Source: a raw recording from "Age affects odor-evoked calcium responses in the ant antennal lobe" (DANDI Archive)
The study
The authors image odour-evoked calcium signals in the antennal lobe of living clonal raider ants (Ooceraea biroi, clonal line B) and ask whether odour coding differs between young, nurse-like workers (about two weeks old) and older, forager-like workers (about two months old). Ants received five general odorants, two alarm pheromones or paraffin oil solvent; odours were at 3% or 48%.

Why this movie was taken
It is one recording of many in that collection, not chosen for what it shows; it may be uneventful. A 61-day-old worker received 3% isopropanol, a general odorant, triggered from 2.4 to 7.4 s. GCaMP6s in Orco-positive olfactory sensory neurons reports calcium in their axons in the glomeruli. Two-photon volumes of the right antennal lobe; up is lateral, right is anterior. Top row: mean of 4 planes 25-70 µm deep; bottom: 4 planes 85-130 µm deep; other glomeruli are missed. Left: fluorescence. Right: dF/F against the first 3 volumes (dark grey no change, brighter a rise, black a fall). 40 volumes, 1.21 s apart, 0 to 47.18 s; 0.385 µm per pixel. Planes were aligned in x and y only, so depth shifts can cause flicker or mottling; bleaching can cause slow dimming.

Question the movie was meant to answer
Does calcium in the antennal lobe change around the isopropanol stimulus in this older ant, and if so where, when and for how long?

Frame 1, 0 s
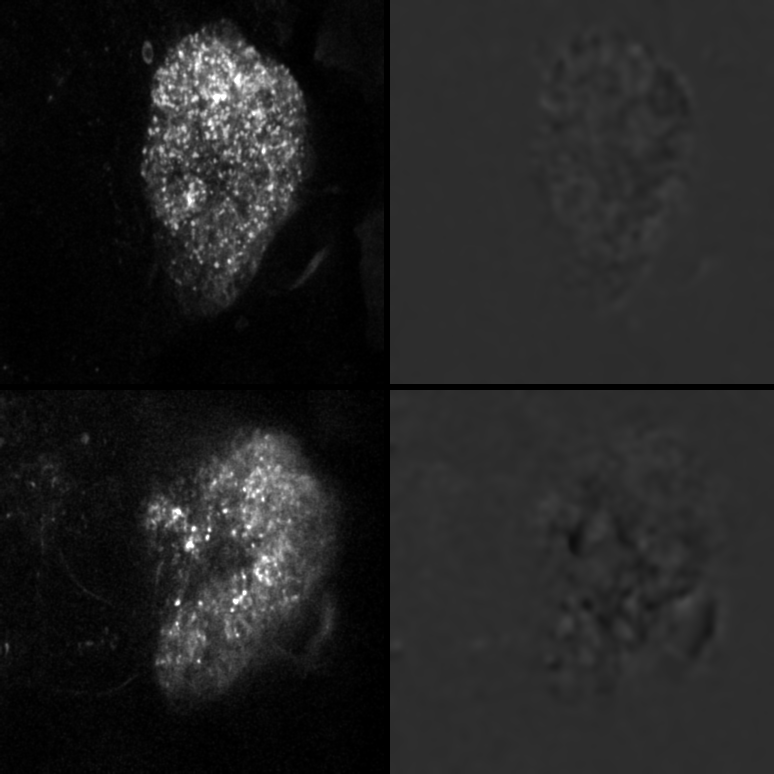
The antennal lobe is at rest, about 2.4 s before isopropanol is triggered. It is the ant's first olfactory relay. Sensory neurons in the antenna detect odorants through receptor channels built from an odorant receptor and Orco, and send axons into the lobe. In insects generally, neurons sharing a receptor converge on the same glomerulus, where they contact projection neurons and local interneurons; clonal raider ants have about 500 glomeruli. When spikes reach the axon terminals, calcium enters and drives transmitter release, and GCaMP6s brightens, fading over a second or more.

Only the sensory axons carry the sensor, so the lobe's outline here is their arbor. In the shallow planes they fill an oval neuropil with dense bright puncta, probably terminal swellings or bright sensor deposits. In the deeper planes they surround a dimmer core, probably tracts or unlabelled processes. This resting glow reflects sensor amount as well as calcium, so brightness alone does not mean activity.

No glomerulus stands out in dF/F. The deeper lobe is mottled, with paired light and dark patches at its anterior edge and core that suggest slight tissue movement within the baseline. The experiment asks whether dilute isopropanol recruits any glomeruli in this old, forager-aged worker.

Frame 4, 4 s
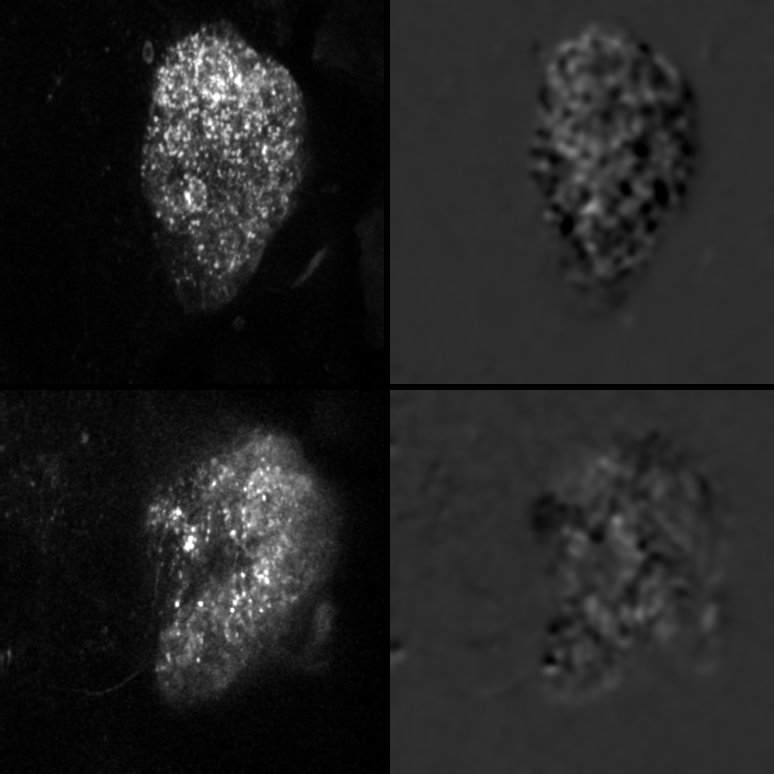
The antennal lobe shifts abruptly about 1.2 s after isopropanol is triggered, and tissue movement explains this better than a calcium response. Within one volume, light and dark patches the size of single puncta break out across the whole shallow lobe and, more weakly, the deeper lobe. At the same time the fluorescent puncta rearrange and the shallow lobe's medial tip dims, as if the planes now cut different axon swellings.

A glomerular response should be a compact rise filling one glomerulus. Odours can also lower calcium, through receptor inhibition or GABA acting on the terminals, but scattered small falls interleaved with rises fit displacement better. The strongest rise lies by a bright cluster in the medial, posterior part of the shallow lobe; it could be calcium, but puncta moving into focus would look the same.

The ant may have moved its antennae or muscles, perhaps reacting to the odour or air, or by coincidence. A weak response could be hidden underneath, so persistence is the next test.

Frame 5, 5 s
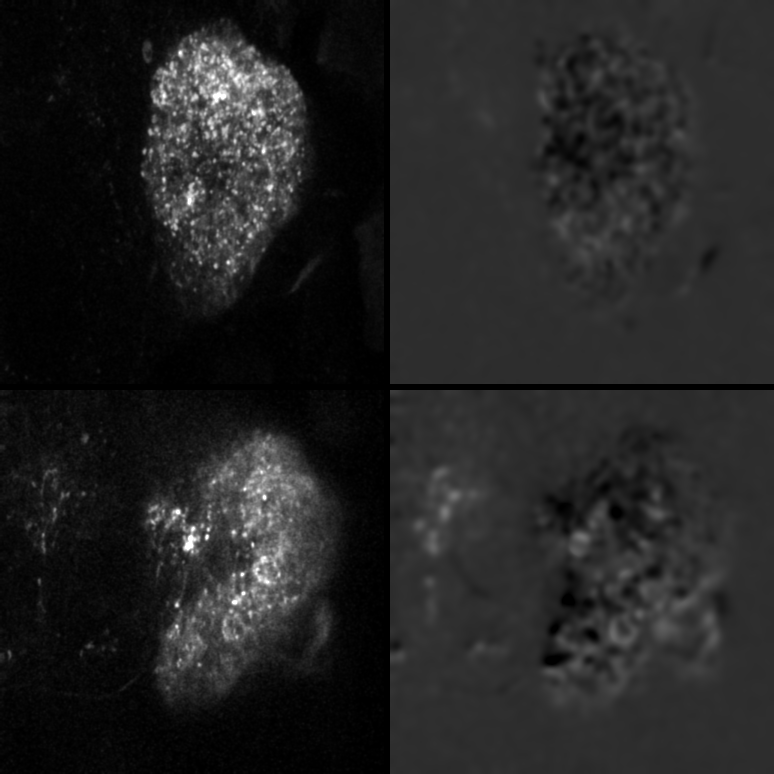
Beaded fibres just posterior to the antennal lobe have switched on together, and this is the clearest calcium signal so far. They were faintly visible at rest, and the same strands and varicosities now brighten in place, by about 85% in the deeper planes, some 2.4 s after isopropanol was triggered; fainter strands beside the shallow lobe start to brighten too. The tissue is moving, so depth may add to this, but a shift should swap strands rather than light the same ones at both depths. The fibres also brightened at 4-5 s in another isopropanol and an ethanol recording from this ant, so the response is probably tied to the stimulus, though odour, air and the ant's own movement are not separable. They could be Orco-positive axons ending outside the lobe, as in mosquitoes (PMC5063964), or other neurons carrying the sensor.

Inside the lobe the shallow rises have not persisted, and mild dimming replaces them posteriorly and centrally. The deeper lobe shows small rings of labelled axon, probably glomerular rims entering the planes, since honeybee sensory axons stay mainly in the outer glomerulus (PMC4148592). The small rise beside the posterior clump has also reached about 20%.

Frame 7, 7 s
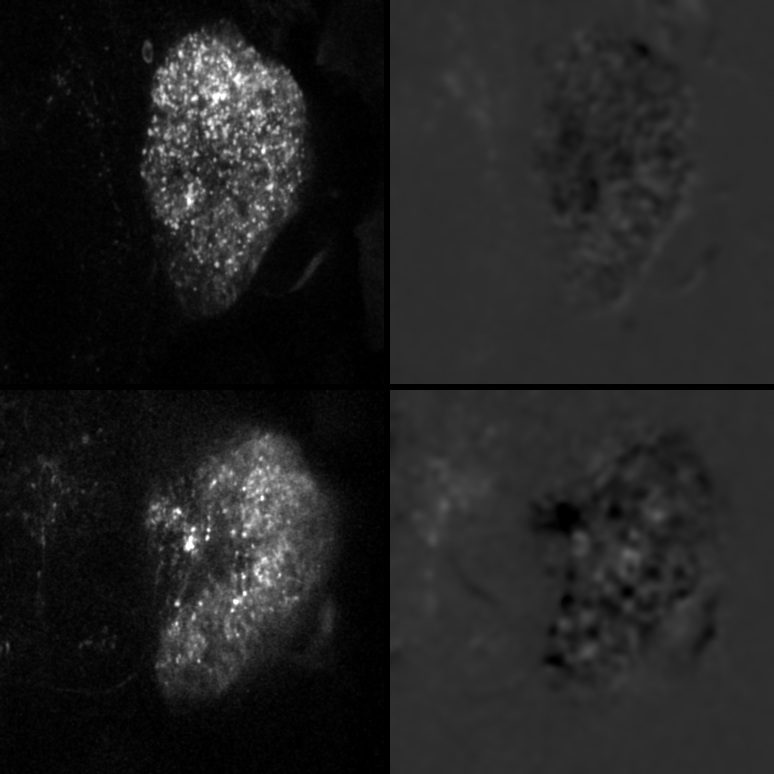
The beaded fibres posterior to the antennal lobe are already declining while isopropanol is still on, whereas inside the lobe there is still no clear glomerular response. In the deeper planes they fall from about 85% above rest at 5 s to about 45% at 7 s without changing their layout; the strands beside the shallow lobe peak at 6 s, near 50%. A graded decline in fixed strands fits calcium clearing from the fibres and slow GCaMP6s decay, perhaps with adaptation, better than a jump in depth.

The lobe is meanwhile settling partway back. The shallow mottling has weakened to a mild, patchy dimming in its posterior and central parts. In the deeper lobe, the posterior clump of puncta has darkened over successive volumes, by about 20%; inhibition of those axons is possible, but puncta slipping out of focus is likelier, since small rises and falls sit side by side nearby.

A few small deep rises persist, one beside that clump and others near the core, including one where a ring was. They could be weak calcium signals in single glomeruli, but lasting displacement would hold them equally well.

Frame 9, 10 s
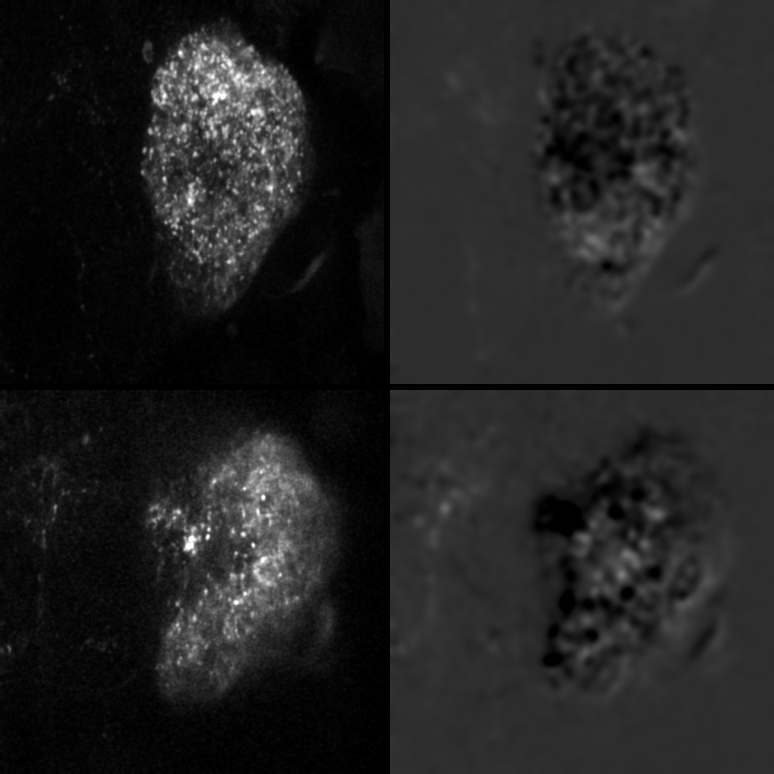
The beaded fibres posterior to the lobe remain bright 2 s after isopropanol ended, at about 35% above rest in the deeper planes, and their smooth decline continues through another displacement of the lobe itself. Within one volume of the odour ending, the shallow lobe's posterior and central parts darken, and by 10 s the fall has spread laterally while a patchy rise strengthens toward the medial end. Sensory axons can drop below baseline after an odour, but these falls are broken up at the scale of single puncta. The unresponsive-looking sliver anterior to the lobe also moves, and a different thin fibre comes into view posterior to the shallow lobe, so the planes have probably changed depth. The beaded fibres hold their layout and fade gradually through this, so depth alone does not account for their signal.

In the deeper lobe, the posterior clump has darkened further and more punctum-sized falls have appeared. The small rises near the core remain about 2 s after the odour. Slow GCaMP6s decay could still explain that, but with no visible decline they look more like displaced axon structure than a fading isopropanol response.

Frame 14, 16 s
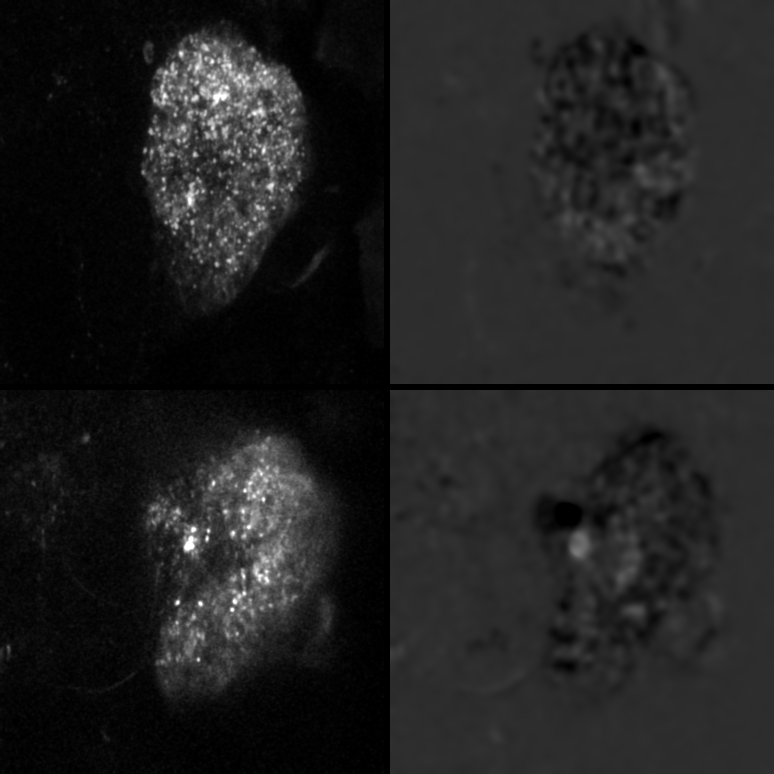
The beaded fibres posterior to the lobe return to their resting brightness by 12-13 s, ending a signal of about 8 s that began during the stimulus. This looks like calcium clearing, because the deeper lobe keeps much the same displaced arrangement from 10 to 13 s while the fibres fade.

Inside the deeper lobe, the rise beside the posterior clump becomes the most glomerulus-like so far. It had climbed about 20% during the odour, then steps to nearly 40% at 12-15 s in one compact, rounded spot about 7 µm across, and eases by 16 s. The puncta keep their layout as they brighten, so calcium is possible, but slow GCaMP6s decay cannot explain a second step about 5 s after the odour. The spot also lies directly beside the darkened clump, a pairing that displacement could produce, and the same site did not brighten around the odour in another isopropanol recording from this ant.

The tissue is still moving: the lobe's posterior-lateral border darkens, and by 16 s fresh puncta and a curved fibre posterior to the medial lobe have entered the planes. Many punctum-sized falls fade together in both depths, so those axons were probably out of focus rather than inhibited. The clump's fall and a fainter rise near the core remain.

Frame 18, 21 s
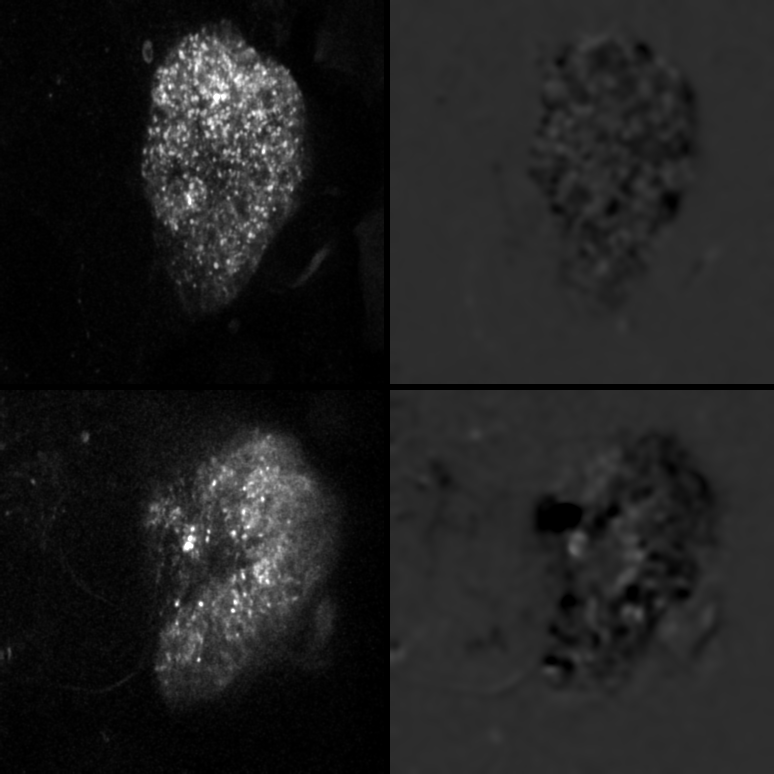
The antennal lobe is still jolting from volume to volume about 9-13 s after isopropanol was triggered off, and its sensory axons show no new glomerular response. The shallow lobe's falls and medial rise almost vanish at 17 s, a different pattern appears at 18 s, and the arrangement of 10-16 s returns at 19 s before weakening at 21 s. Calcium in slow GCaMP6s axons would not flip like this, and the sliver anterior to the lobe also swings from a fall at 18 s to a slight rise at 19 s. The deeper lobe too moves back toward its earlier arrangement at 19 s, yet the beaded fibres posterior to it stay dim. That separates their signal during the odour from this displacement and strengthens a calcium origin.

The near-return to baseline at 17 s argues against lasting inhibition or marked bleaching in the shallow axons. One small fall at the anterior border does persist.

In the deeper lobe, the compact spot fades and shrinks gradually. That could be a late calcium rise decaying, but the neighbouring clump's fall widens and new punctum-sized falls appear medially and centrally as it does so. Continuing displacement is therefore the likelier cause, although the spot's smooth fade leaves some doubt.

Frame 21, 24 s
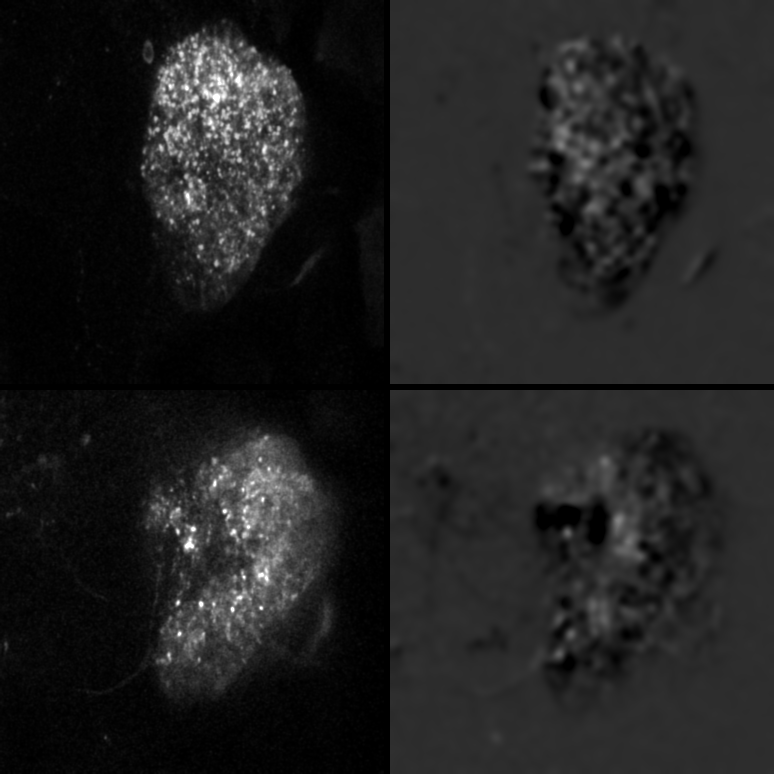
The antennal lobe steadies briefly, then jolts again at 24 s, more than 16 s after isopropanol was triggered off. The shallow axons come close to baseline at 22 s, mottle mildly at 23 s, then break into mixed rises and falls one volume later, while the medial tip dims and the sliver anterior to the lobe brightens. The shallow pattern is nearly the same as at 4 s, so the tissue has probably been pushed the same way again, and the burst during the odour needs no calcium response in the lobe. Such jolts do not need the odour, but the first may not have been coincidental: this ant's lobe also shifted at 4 s in another isopropanol and an ethanol recording. The beaded fibres posterior to the lobe stay dim in this jolt, again separating their earlier signal from movement.

In the deeper lobe, the compact spot beside the posterior clump lingers to 23 s, then shrinks to a single punctum in the same jolt. That abrupt loss favours displacement, though it cannot exclude an earlier calcium rise. A new fall has grown anterior to the clump, and beside it the rise along the core strengthens. That rise was present at 21 s and nearly absent at 22 s, so axons moving in and out of focus explain it better than a late glomerular response.

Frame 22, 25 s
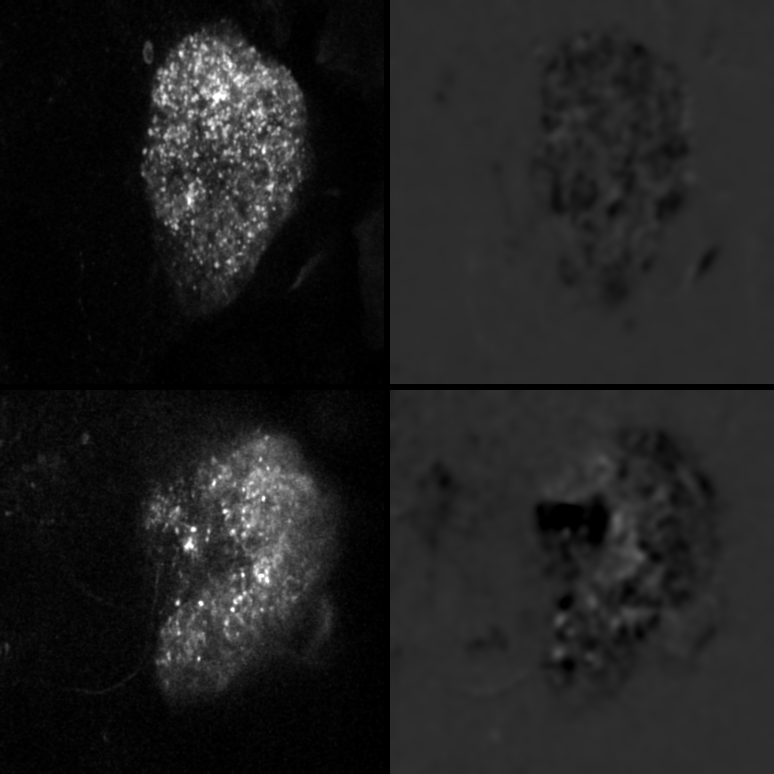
The shallow axons recover from the 24 s jolt within a single volume, which marks it as a brief tissue movement rather than a calcium event. The strong mix of rises and falls collapses to faint, patchy dimming, faster than GCaMP6s would usually let a large calcium rise decay. The sliver anterior to the lobe flips from mainly brightening to a fall in the same step, so the planes probably moved back past their starting depth.

The deeper lobe does not recover with it. The last punctum of the compact spot is gone, and the falls on either side have merged into one dark band, while part of the bright clump still glows. Prolonged inhibition could lower calcium there, but the step-like growth with each jolt, about 18 s after the odour, fits lasting displacement of bright puncta better. The rise along the core now holds for a second volume and reaches further medially, too late and too diffuse to assign to isopropanol.

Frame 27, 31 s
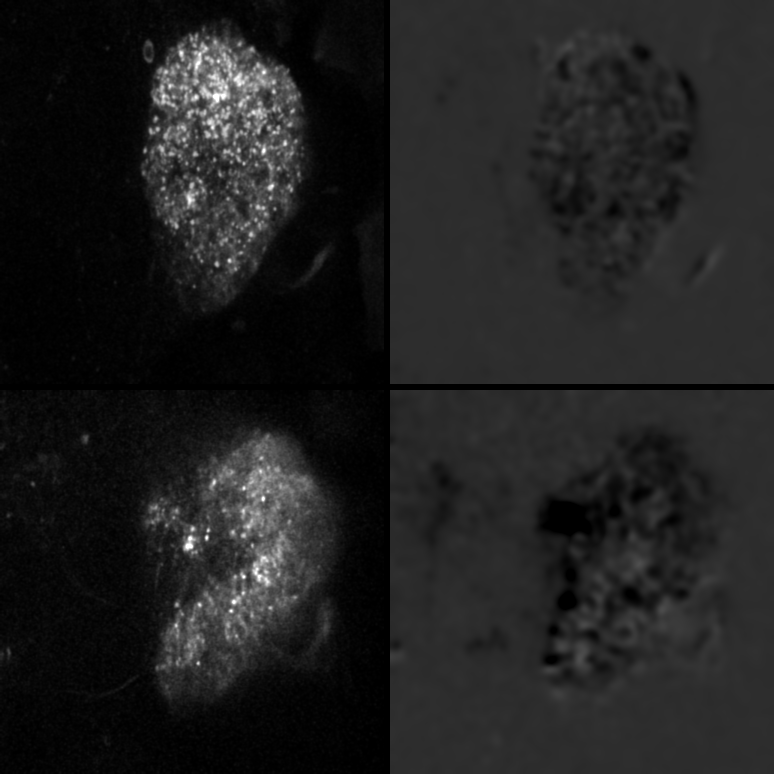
The deeper lobe switches between two arrangements, which fits tissue moving back and forth better than glomeruli firing. The rise along the core fades sharply at 27 s and is gone by 29 s, returns in nearly the same place at 30 s, and fades again by 31 s. A smaller rise at the lobe's posterior-lateral border, seen at 24-25 s, comes back with it at 30 s. Glomeruli could fire repeatedly, but loss of most of the rise within one volume, locked to changes elsewhere in the lobe, is unlike independent slow GCaMP6s signals. A recurring muscle or haemolymph movement is a possible cause.

The dark band does not follow this cycle fully. Its anterior half eases at 27-29 s and deepens at 30 s but never clears, and its posterior part over the clump persists throughout, so lasting displacement underlies the switching. A small round fall medial to it also stays, where a bright punctum has dimmed, so some axon structure has probably left the planes.

The shallow axons keep a mild, changing dimming, deepest at 29-30 s, with a persistent fall along the anterior border. About 24 s after odour offset, nothing resembles a lingering isopropanol response.

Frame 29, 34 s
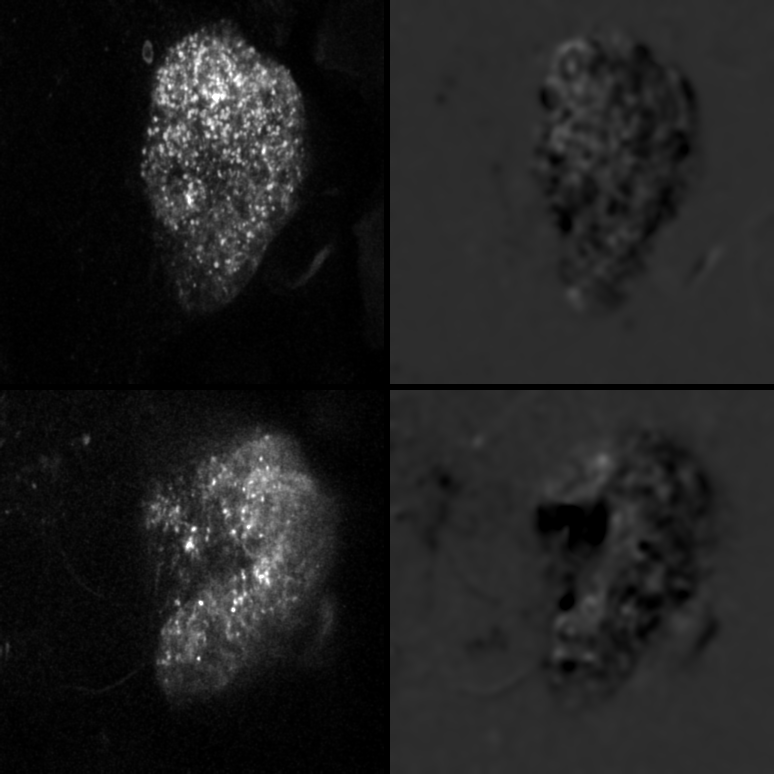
The deeper lobe holds the first of its two arrangements through 33 s, then switches to the other within one volume at 34 s, with both depths changing together. The dark band sharpens anterior to the posterior clump, and a weaker rise along the core returns, as at 24-25 s and 30 s. The intervals are uneven, so an intermittent body movement, perhaps muscular, is likelier than a steady rhythm.

The compact rise at the posterior-lateral border also returns. It could be one spontaneously active glomerulus, but it has appeared each time the lobe took this arrangement, at 24-25 s and 30 s as well. The tissue anterior to the deep lobe flips from a rise to a fall in the same step and a fine fibre posterior to the medial lobe brightens, so displacement explains it better.

The shallow axons mottle more strongly, with a faint ring near the posterior-lateral end, probably a glomerular rim entering the planes, and a small rise at the medial tip. About 26 s after the odour, none of this can be assigned to isopropanol.

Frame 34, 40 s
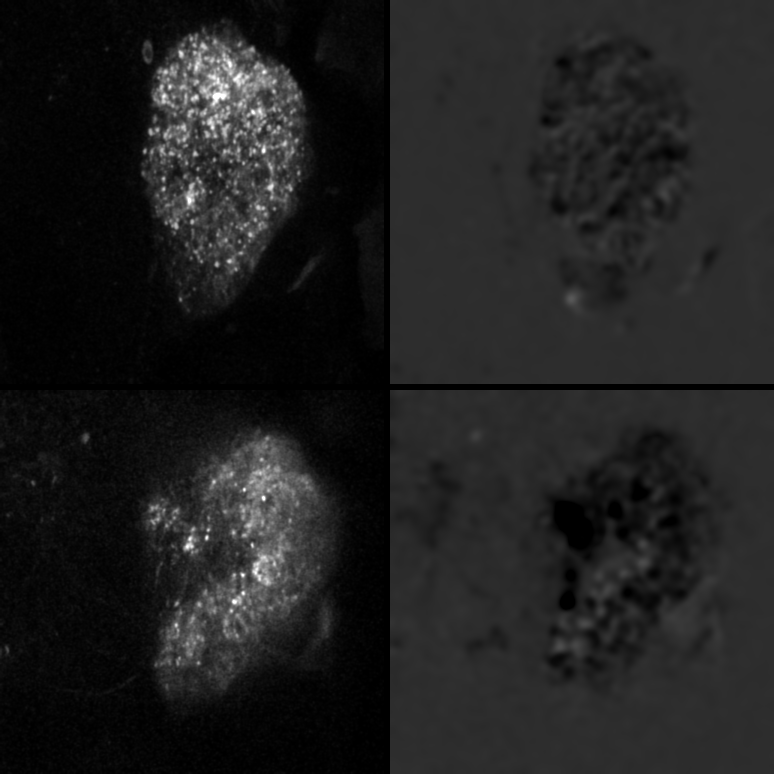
The antennal lobe keeps switching between the same two deep arrangements rather than entering a new one. The posterior-lateral rise lasts through 35 s, nearly vanishes at 36 s, returns strongest at 38 s alongside a ring in the medial lobe and the rise along the core, and is gone by 40 s. It returns with strong mottling at both depths, which favours axon structure moving through the planes over one spontaneously active glomerulus. At 40 s the deeper axons are back close to their arrangement of 31-33 s, though with a slow drift added: round falls stand out anterior to the clump and fine rises scatter along the core, where a ring of puncta, possibly a glomerular rim, is now in view.

The depths are not rigidly coupled: the shallow axons nearly recover at 35 s while the deep pattern holds, so the tissue probably tilts or deforms.

A small rise at the shallow medial tip persists throughout. Calcium there is possible, but a punctum newly in focus is likelier, and nearly 33 s after odour offset it cannot be assigned to isopropanol.

